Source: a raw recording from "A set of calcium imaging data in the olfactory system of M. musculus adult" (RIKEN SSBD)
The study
The collection holds in vivo two-photon GCaMP recordings from sensory neuron cell bodies, their axon terminals in olfactory bulb glomeruli, and mitral/tufted cells of adult mice. It compares activity during nasal airflow and during odors at several dilutions.

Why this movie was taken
It is one full-field recording of many, with enanthaldehyde 1:100 (dilution inferred from the file name) in a living, tracheotomized mouse. GCaMP3 (brighter when calcium rises) is in mitral/tufted cells, inferred to be dendrites in glomeruli. Artificial sniffing, one cycle per 0.6 s, is also inferred. Both panels show the same 509 x 509 µm field, 1.99 µm per pixel. Left: fluorescence in gray. Right: dF/F against the mean of 48-53 s; black no change, red +30%, yellow +80%, white +150% or more, blue -25%, cyan -50%. The 88 frames, 0.429 s apart, cover 39.9-77.3 s of an 81 s recording. Odor times were not recorded; onset at about 55 s is inferred from signal timing in sampled trials of the series. The 3-frame running mean and blur soften fast or fine changes; motion and bleaching are uncorrected. Sniffs are not resolved, and flicker or banding may be aliasing.

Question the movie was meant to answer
Does fluorescence change around the inferred odor time, and if so where, in which direction and for how long?

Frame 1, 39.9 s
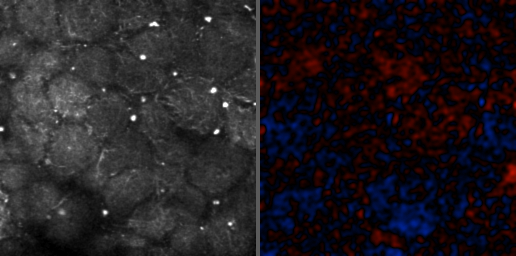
This is the glomerular layer of a living mouse's olfactory bulb. Each rounded domain, roughly 80-100 µm across, is probably one glomerulus, where sensory axons that typically share one odorant receptor excite the dendritic tufts of a small set of mitral and tufted cells. Those cells carry GCaMP3, which brightens as calcium enters during synaptic excitation and spiking, so a tuft's fluorescence reports its glomerulus's output activity. Darker seams separate the domains, where periglomerular cell bodies normally sit unlabelled, and fine bright fibres in some domains are probably dendrites. Local interneurons inhibit the tufts, so an odor can raise activity in some glomeruli and lower it in others. Enanthaldehyde, a seven-carbon aldehyde, will test which do which, against whatever drive the artificial sniffing itself supplies.

About 15 s before the inferred odor onset, the network is near baseline. Calcium differs only weakly from the reference, mostly by less than 30%, but some glomerulus-sized patches sit slightly above it and others slightly below. Whole tufts therefore probably fluctuate together, spontaneously or with airflow. Bleaching alone should leave early frames uniformly brighter, so it cannot explain the mixture; slight tissue movement could contribute. Resting brightness differs between glomeruli, but it also depends on GCaMP3 expression and focal depth.

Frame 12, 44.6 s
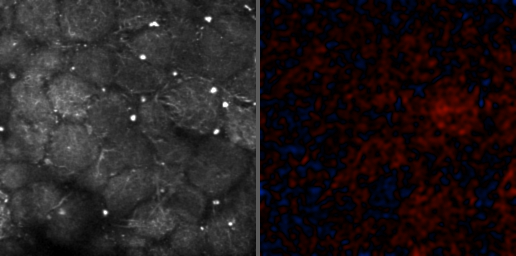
Before any expected odor, individual glomeruli are rising and falling on their own schedules, so the mitral and tufted tufts are probably responding to ongoing drive from spontaneous input or airflow; in other mice airflow alone drives receptor axons in about half of glomeruli [PMC13116878]. A fibre-rich glomerulus low in the field starts about 8% below its reference, is near it within a second, and by 43.8 s rises to about 12% above it together with adjoining tissue. Less than a second later that rise has largely faded, a pace GCaMP3 could follow if a brief burst of calcium entry ended. The large glomerulus with conspicuous dendrite-like fibres, nearer the middle, is instead mildly raised from about 41.6 s and strongest now, near 9%, while its neighbour at the field edge stays low until nearly the end.

The largest early signal belongs to a small glomerulus cut by the field edge beyond the large dim one: it begins nearly 20% high and sinks to about 10% by 44 s.

This staggered timing fits separate glomerular inputs and local inhibition better than bleaching or one shared brightness change. Small focal shifts could still contribute, because paired gains and losses flank some bright spots. Apart from that edge glomerulus, whole-glomerulus changes stay near 10%, the background any odor response must exceed.

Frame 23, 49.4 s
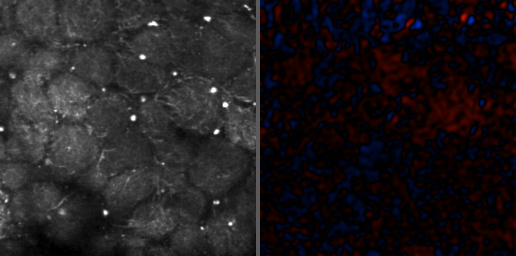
Still before the inferred odor, the two fibre-rich glomeruli overlap and then part. At 45.1 s both are raised by about 8-9%, so they are not simply taking turns. The large one loses its rise within about a second and by 46.3 s dips slightly below reference, while the one lower in the field fades more slowly, flickers weakly near 5% around 46.8 s and is back at reference by 47.6 s. The large glomerulus is weakly raised once more by 49.4 s, with a fainter patch in a neighbouring glomerulus. Each rise covers much of one glomerulus, as expected if its mitral and tufted tufts share sensory input and couple to one another. The lower glomerulus has now risen at least twice within a few seconds, which suggests recurring bursts of excitation, spontaneous or airflow-driven. The overlap argues for independent timing, perhaps with some shared drive, rather than mutual inhibition.

The quiet at 48.5 s is partly built in, because it falls within the reference window. Paired gains and losses at bright spots by 49.4 s indicate a small tissue shift, which cannot easily explain the broad, glomerulus-wide rises. No response exceeds the earlier background.

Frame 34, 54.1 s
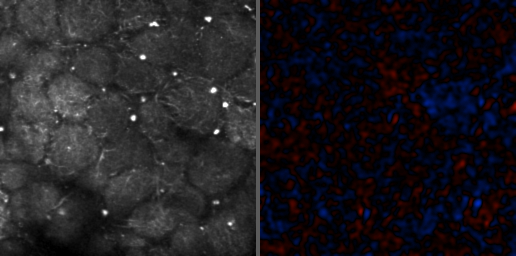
Just before the inferred odor, the large fibre-rich glomerulus loses its mild calcium rise and falls slightly below reference. Its rise weakens by 50.2 s and is gone by 51.1 s, then its tufts stay about 3-4% low from about 51.5 s through 54.1 s. The lower fibre-rich glomerulus also dips, by up to 7% between 52.4 and 53.7 s, and has largely recovered by 54.1 s. The two now run low together, as they earlier ran high together, which again fits independent or partly shared drive rather than reciprocal inhibition.

The tufts probably lost a burst of spontaneous or airflow-driven excitation and their calcium was cleared; interneuron inhibition could add to this but cannot be separated here. The reference window includes the large glomerulus's own rise, so part of its dip is simply a return to rest. Tissue shift, clearest around bright spots at 51.1-51.9 s, does not explain dips that persist after those pairs fade at 52.4 s. Whole-glomerulus changes remain within about 10%, so no odor response is evident yet.

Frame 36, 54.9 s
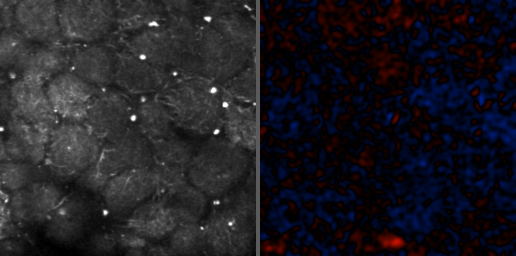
The first candidate odor response appears: a small, compact patch, probably part of one glomerulus, just beyond the lower fibre-rich glomerulus at the field edge. Its mitral and tufted tufts are near baseline at 54.1-54.5 s, then stand roughly 15-20% above reference at 54.9 s, about twice its earlier fluctuations. If enanthaldehyde has arrived, receptor axons there are probably releasing glutamate and driving calcium into the tufts. One frame cannot yet separate this from another spontaneous burst, and the running mean could spread a slightly later rise back into this frame.

Meanwhile the shallow dip, only about 2-6%, widens from the large fibre-rich glomerulus into its edge neighbour and several glomeruli below, while tissue at the opposite edge rises weakly. Lateral inhibition recruited by odor could lower tufts this broadly, but the dip began before the focal rise and ignores glomerular borders. A shift in airflow-linked drive, or row banding from the scan, could produce the same pattern.

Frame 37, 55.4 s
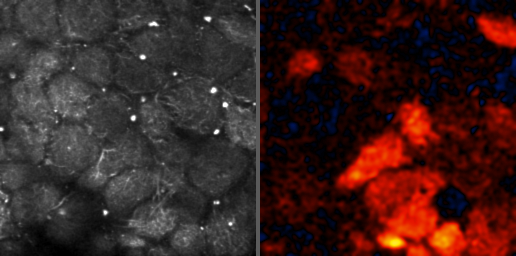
The odor response now breaks out across many glomeruli within one 0.43 s step, so the compact patch beyond the lower fibre-rich glomerulus was probably its first sign. That patch reaches about 70%, a small round neighbour follows closely near 50%, and the lower fibre-rich glomerulus and several toward the middle rise roughly 35%, with scattered responders farther off. Enanthaldehyde has probably activated receptor axons of several types, whose glutamate release drives calcium into mitral and tufted tufts. Sharp borders fit separate sensory inputs, and dendrites brighten visibly in the lower fibre-rich glomerulus. The patch's lead probably means stronger or faster input: its small round neighbour lies in the same scan rows yet was still at baseline a step ago, so scan timing alone cannot produce it.

The onset is uneven: the large fibre-rich glomerulus has barely begun to rise, while one round glomerulus among active ones stays slightly below reference. Lateral inhibition could hold its tufts down, though they were already low. Elsewhere much of the earlier broad dip has reversed, which weakens inhibition as its explanation.

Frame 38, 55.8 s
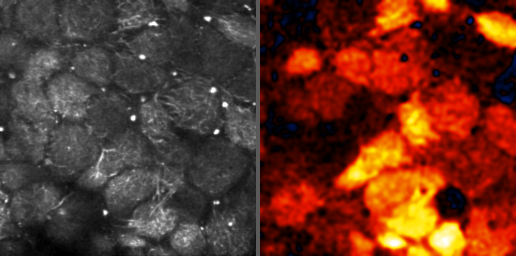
The odor response is still building and recruiting. Glomeruli active a step ago roughly double their rise: the compact patch and its small round neighbour near 120%, and the lower fibre-rich glomerulus around 80% or more. Continuing receptor-axon drive is probably loading their mitral and tufted tufts with calcium faster than it is cleared, although the running mean stretches this climb.

New responders include glomeruli at the far edge, up from near baseline to about 55-70%, with their dendrites now standing out, and weaker ones nearby. They probably have weaker input or slower recruitment, because the slim glomerulus in the same scan rows was already up by about 25% a step ago; row-by-row scanning therefore cannot explain their delay. The large fibre-rich glomerulus now rises about 30%, joining late rather than failing to respond.

Selectivity persists: the round holdout stays at reference beside strongly active neighbours, neither rising nor deepening. It may lack suitable receptors, or local inhibition may offset its excitation. A central glomerulus also barely changes.

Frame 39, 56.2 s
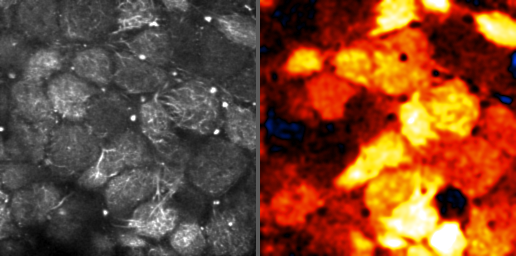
The large fibre-rich glomerulus now joins the strong responders: its rise more than doubles, from about 30% to 75%, and its dendrites stand out as calcium loads the mitral and tufted tufts. Its smaller neighbour was already near 75% and reaches about 120%. The two lie in largely the same scan rows, so scan timing cannot explain this difference. More likely the large glomerulus has weaker or slower receptor input, or early inhibition that excitation has now overcome.

Growth is uneven. Glomeruli toward the far edge and middle keep climbing, and weak ones, including the large dim glomerulus below the fibre-rich one, reach roughly 40%. The broad domain beside the lower fibre-rich glomerulus gains little, perhaps because drive and calcium clearance are nearing balance there. The compact patch is close to the display's ceiling, which may hide further increase.

The round holdout stays within a few percent of reference, so even this wider recruitment remains selective and has not yet visibly suppressed it.

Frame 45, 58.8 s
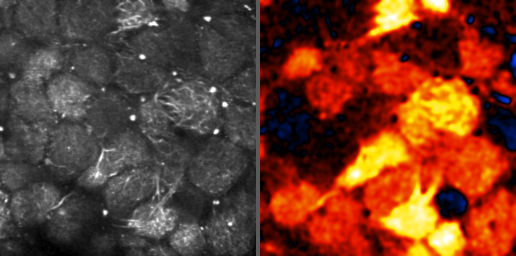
The shared odor response peaks around 56.7 s, then splits into different time courses. The slim glomerulus at the far edge, above 100% at its peak, loses most of its calcium signal within about a second, close to the pace of GCaMP3 decay, so its excitation probably stopped abruptly. The compact first responder collapses too, from about 140% to 25%, and the oval glomerulus of the middle row drops from about 80% to a plateau near 35%. The large fibre-rich glomerulus fades more slowly, from just over 100% to about 75%, while its smaller neighbour, which peaked higher, declines to about 65%.

Other tufts keep climbing through these losses: one adjoining the slim glomerulus, slowly rising since about 56 s, reaches about 30%, and a pair on the opposite side creeps up to 35-40%, with a dendrite emerging. Simple odor removal therefore cannot explain the early losses; receptor-axon adaptation or local inhibition probably contributes.

The large glomerulus's edge neighbour swings from about 40% above reference to slightly below it by 58.8 s, suggesting that inhibition outlasts excitation there. The round holdout, a little above reference until 57.5 s, now slips about 4% below it, so its suppression may be starting several seconds after the first excitation.

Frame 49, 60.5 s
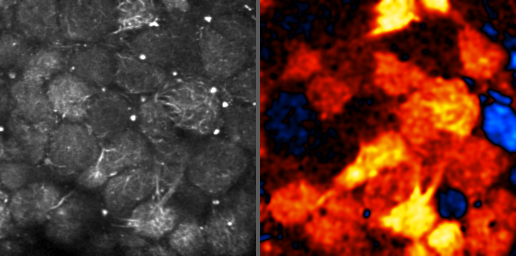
The network moves from shared excitation toward a mixture of sustained, fading and suppressed glomeruli. The large fibre-rich glomerulus's edge neighbour changes most: from slightly below reference, its calcium falls within about 1.3 s to roughly 25% below it, then stays low through 60.5 s. A loss this deep means its mitral and tufted tufts probably had considerable resting activity, perhaps airflow-driven, that is now shut off. Interneurons recruited by still-active glomeruli probably inhibit them, though reduced receptor-axon release or the tufts' own after-inhibition could contribute. The drop fills one glomerulus and stops at its border, so tissue movement is unlikely to explain it.

The round holdout sinks to about 8% below reference without matching this fall, so suppression is as selective as excitation. The large fibre-rich glomerulus and its smaller neighbour fade to about 60% and 40%, as drive adapts or inhibition grows. The compact first responder is almost spent, near 10%, whereas the lower fibre-rich glomerulus still holds about 90%. The strongly active pair at the opposite edge remains near 100%, so odor drive probably continues.

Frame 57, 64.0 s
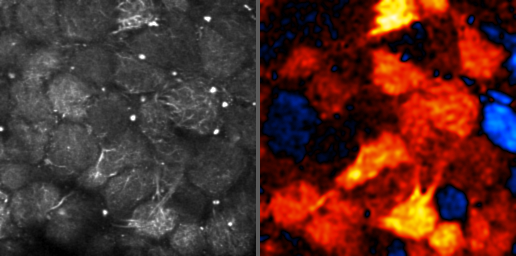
The odor response is running down slowly and unevenly, while the suppressed glomeruli stay low. The large fibre-rich glomerulus eases from about 60% to 40% over 3.5 s, much slower than GCaMP3 itself decays, so its tufts probably still receive excitation that is weakening through growing inhibition or receptor-axon adaptation; in other mice habituation of glomerular responses after prolonged odor was traced to the receptor neurons [PMC4585128]. The lower fibre-rich glomerulus and its small round neighbour also fade, yet stay around 60-75%. Of the pair at the opposite edge, the fibre-rich member holds near 95% while its partner falls from about 100% to 55%, so one global loss of odor or bleaching cannot explain the pattern.

The compact patch, the first responder, has reached baseline, and the tissue next to it at the field edge now follows, from about 70% to 25%, so input to this group is probably stopping or being shut down.

The suppressed edge neighbour deepens slightly, to almost 30% low, although the large glomerulus beside it has dimmed. Inhibition scaled simply to that neighbour's output therefore looks less likely; more distant glomeruli or lost resting input may sustain it. The round holdout remains about 10% low, and a domain at the opposite side has joined it weakly.

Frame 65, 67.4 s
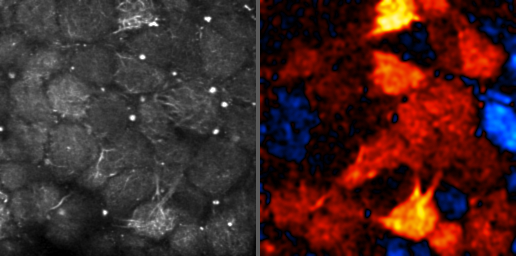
After three seconds of slow rundown, several glomeruli lose calcium almost together, in the last 0.43 s step. The elongated glomerulus with a bright dendrite near the middle, still about 45% at 67.0 s, falls to roughly 25%. The pair toward the opposite side drops from about 30% to below 20%, the broad domain beside the lower fibre-rich glomerulus from about 13% to almost nothing, and that glomerulus's small round neighbour fades as well. A drop this fast fits excitation stopping while GCaMP3 unloads, perhaps as enanthaldehyde starts to leave and the most weakly driven receptor axons fall silent first.

The lower fibre-rich glomerulus shares scan rows with several of these yet stays near 60%, so row banding is an unlikely cause; the fibre-rich glomerulus at the opposite edge stays above 90%. Their tufts may still have effective receptor input or self-sustaining dendritic excitation. The large fibre-rich glomerulus had already eased to about 25%.

The suppressed edge neighbour and round holdout stay low, and the tissue beyond the lower fibre-rich glomerulus, next to the compact first responder and active for ten seconds, crosses to about 8% below reference, so inhibition or lost resting drive has not lifted.

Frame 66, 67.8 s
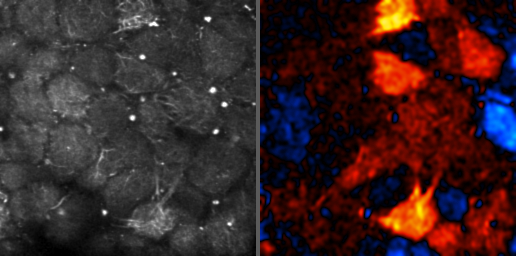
The odor response keeps collapsing in the weaker glomeruli. In this 0.43 s step the large fibre-rich glomerulus falls from about 20% to 10%, and the elongated glomerulus from roughly 25% to 15%. The lower fibre-rich glomerulus's small neighbour fades too. Losing about half of the signal this fast fits calcium being cleared from mitral and tufted tufts after receptor-axon drive stops, as if enanthaldehyde is leaving.

The two strongest glomeruli now also begin to slip, the lower one to about 55% and the one at the opposite edge from about 90% to 70%, so their drive is probably weakening as well. The latter's partner falls with it, from about 35% to 20%, so the decline now reaches most active glomeruli.

The glomerulus between the elongated and lower fibre-rich ones drops from near baseline to slightly below it. Loss of weak excitation could be unmasking inhibition, but the shift is small and a field-wide dip in airflow drive or scan banding could mimic it. The suppressed edge neighbour and round holdout show no recovery.

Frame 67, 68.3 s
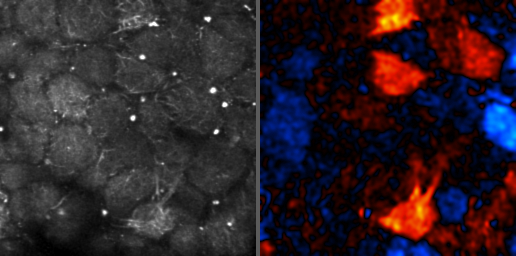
Odor-driven excitation now persists mainly in the strongest glomeruli. The large fibre-rich glomerulus loses its last 10% and ends slightly below reference, while the elongated glomerulus falls from about 15% to baseline. Their mitral and tufted tufts are probably clearing calcium after receptor-axon drive has stopped. However, tissue around both drops too, across glomerular borders, so an airflow-linked dip or scan banding may exaggerate the fall.

The lower fibre-rich glomerulus slips to about 40%, though its dendrites stay loaded, and its counterpart at the opposite edge falls to about 50%. The latter's partner drops again, to about 10%, which fits enanthaldehyde drive weakening more widely.

One tuft moves the opposite way: the small glomerulus cut by the field edge, beyond the large dim one, jumps from about 3% to 17% in this step. Rising exactly as the others collapse, its mitral and tufted cells are probably rebounding or being released from inhibition.

The glomerulus between the elongated and lower fibre-rich ones returns to baseline, so its last dip was probably flicker. The suppressed edge neighbour and round holdout stay low, so their suppression is outlasting much of the excitation.

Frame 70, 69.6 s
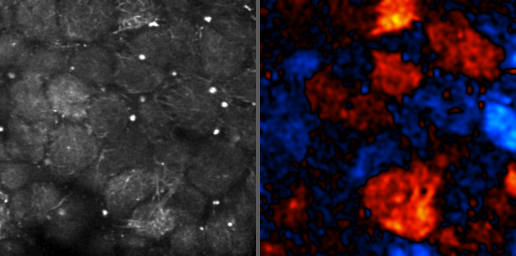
The decline gives way to delayed excitation. The small glomerulus cut by the field edge, the first to turn upward, reaches about 30%. The glomerulus between the elongated and lower fibre-rich ones, near baseline at 68.3 s, follows within about half a second, rising faintly by 68.7 s to roughly 20% by 69.6 s. Coming as other responses fall, these are probably off responses, in which mitral and tufted tufts rebound or escape inhibition as enanthaldehyde leaves, although late sensory input or a spontaneous burst remains possible; juxtaglomerular interneurons in other mice also fire at odor offset [PMC3578271]. The second rise fills its own domain and far exceeds its pre-odor fluctuations of about 3%, which argues against spillover from its active neighbour.

The round holdout climbs from about 10% below reference almost to baseline, so its suppression is lifting too. The elongated glomerulus, in contrast, slips about 7% below reference, and the large fibre-rich one stays about 5% low, so after-inhibition or lost resting drive may follow their excitation. Two central glomeruli rise weakly, as does tissue adjoining an active glomerulus toward the opposite edge, within the range of earlier spontaneous changes. The two strongest fibre-rich glomeruli decline little, and the edge neighbour of the large one stays about 30% low, so the network has not simply reset.

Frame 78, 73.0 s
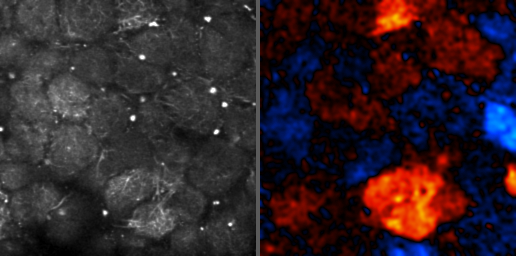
The delayed excitation becomes sustained. The glomerulus beside the lower fibre-rich one climbs from about 20% to nearly 40% by 71.7 s and stays there, and the one cut by the field edge reaches and holds 40-45%, while spontaneous fluctuations before the odor were smaller and briefer. Continuing off responses are therefore more likely than random bursts or one brief rebound. Their mitral and tufted tufts have probably escaped inhibition or receive late receptor-axon input.

On the other side of the lower fibre-rich glomerulus, the round holdout itself now switches sign. It is near baseline at 70.0 s, faintly raised by 71.3 s and about 20% up by 72.1-72.6 s, well beyond its earlier background of some 8%. Tufts suppressed during the odor response are thus becoming excited after it, as rebound or disinhibition would predict.

The two strongest fibre-rich glomeruli barely decline. The oval glomerulus between the large fibre-rich one and the opposite edge holds about 20% through 72.1 s, then fades below 10%. The slim glomerulus that responded so briefly sinks to about 13% below reference. The large fibre-rich glomerulus's dip becomes slightly shallower, but its edge neighbour stays about 30% low, so suppression there has hardly lifted.

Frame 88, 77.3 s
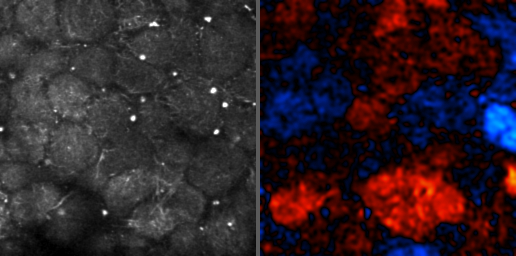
Late excitation shifts its balance as the strongest odor responders run down. The fibre-rich glomerulus at the opposite edge fades steadily from about 45% to below 20%, while the lower fibre-rich one drifts to about 35-40% by 76.4 s, then drops to 20%. Its delayed neighbour weakens too, to about 20%, but the round former holdout on its other side edges up from 20% to 25%, and the delayed glomerulus cut by the field edge stays near 45%. Several tufts are therefore still excited about ten seconds after the main response collapsed.

The opposite-edge partner, silent at 68.7 s, has slowly climbed again to about 20%. Another glomerulus, across the dark gap from the lower cluster, reaches about 20%, with its dendrite brightening, but much of that rise was gradual and only the last frame steps up. Their mitral and tufted tufts may be escaping inhibition or receiving renewed resting drive; the last step alone could be flicker.

The elongated glomerulus returns almost to baseline, so its after-suppression is lifting. The large fibre-rich glomerulus's edge neighbour stays about 30% low, roughly 18 s after falling, so suppression there outlasts most excitation; recovery remains unseen.

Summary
Receptor axons excite mitral and tufted dendrites within glomeruli, while local interneurons can inhibit them; GCaMP3 reports the resulting calcium. From 39.9 to 54.5 s, most glomeruli fluctuated by about 10% or less, probably through spontaneous or airflow-linked drive. A compact patch rose at 54.9 s, many glomeruli followed at 55.4 s, and the shared response peaked near 56.7 s, some glomeruli reaching 100-150%. Time courses then diverged: some tufts lost their calcium within a second or two, while the strongest fibre-rich glomeruli stayed active for about 20 s. Suppression came late: the large fibre-rich glomerulus's edge neighbour rose briefly, then fell 25% below reference by 60.5 s and about 30% to the end, and the round holdout slipped below reference only after about 58 s. Around 67-68 s most remaining responses collapsed, probably as enanthaldehyde left. From 68.3 s, other glomeruli, including the holdout, showed delayed excitation, much of it lasting to 77.3 s. The odor response therefore changed from broad excitation to a different mixture of active and suppressed outputs.

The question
Yes, fluorescence changes strongly around the inferred odor time. Increases begin at 54.9-55.4 s, exceed 30% over about half the field by 56.2-56.7 s, and last from a few seconds to over 20 s. Decreases are fewer: the edge neighbour stays low from about 59 s to the end, and other domains dip more weakly. The frames at 60.5, 67.8 and 77.3 s show both directions. The movie answers where, which way and how long clearly for the larger changes, but duration only partly, because several responses outlast the clip. Two repeat trials of the same odor show the same glomeruli rising within about half a second to a second of this onset, collapsing around 67-69 s and then showing the same delayed responders, whereas the pre-odor fluctuations do not repeat. The response is therefore tied to the stimulus protocol; without recorded odor times or an airflow-only blank, the odor itself is still an inference.

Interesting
1. Late excitation reuses tissue with different histories. The round holdout, about 10% suppressed until 68 s, is the same site as the later-rising tuft, about 25% up at 77.3 s. The delayed glomerulus on the other side of the lower fibre-rich one was already raised during the odor response, fell, then rose again to nearly 40%, and a small glomerulus cut by the field edge turned upward first, at 68.3 s. All three repeat in the other two trials. Rebound or disinhibition could explain them; the sequence is nearly certain, the cause is not. Varying odor duration would show whether the late rise follows odor offset, as it does for off-responding juxtaglomerular neurons [PMC3578271].

2. Suppression in the edge neighbour outlasts excitation in the large glomerulus beside it. It recurs in all three trials but to different depths, about 20-30%. Distant inhibition or lost resting drive is possible; other work finds strong lateral inhibition coming from a few scattered glomeruli [PMC6367436]. Local GABA-receptor block, plus imaging of receptor-axon terminals, would separate these.

3. Strong responders differ in persistence: the compact first responder peaked near 140% and was within 10% of baseline by about 60 s, while fibre-rich glomeruli persisted. Receptor adaptation or local circuitry could differ; moderately sure. Paired axon and tuft imaging across concentrations could distinguish them.

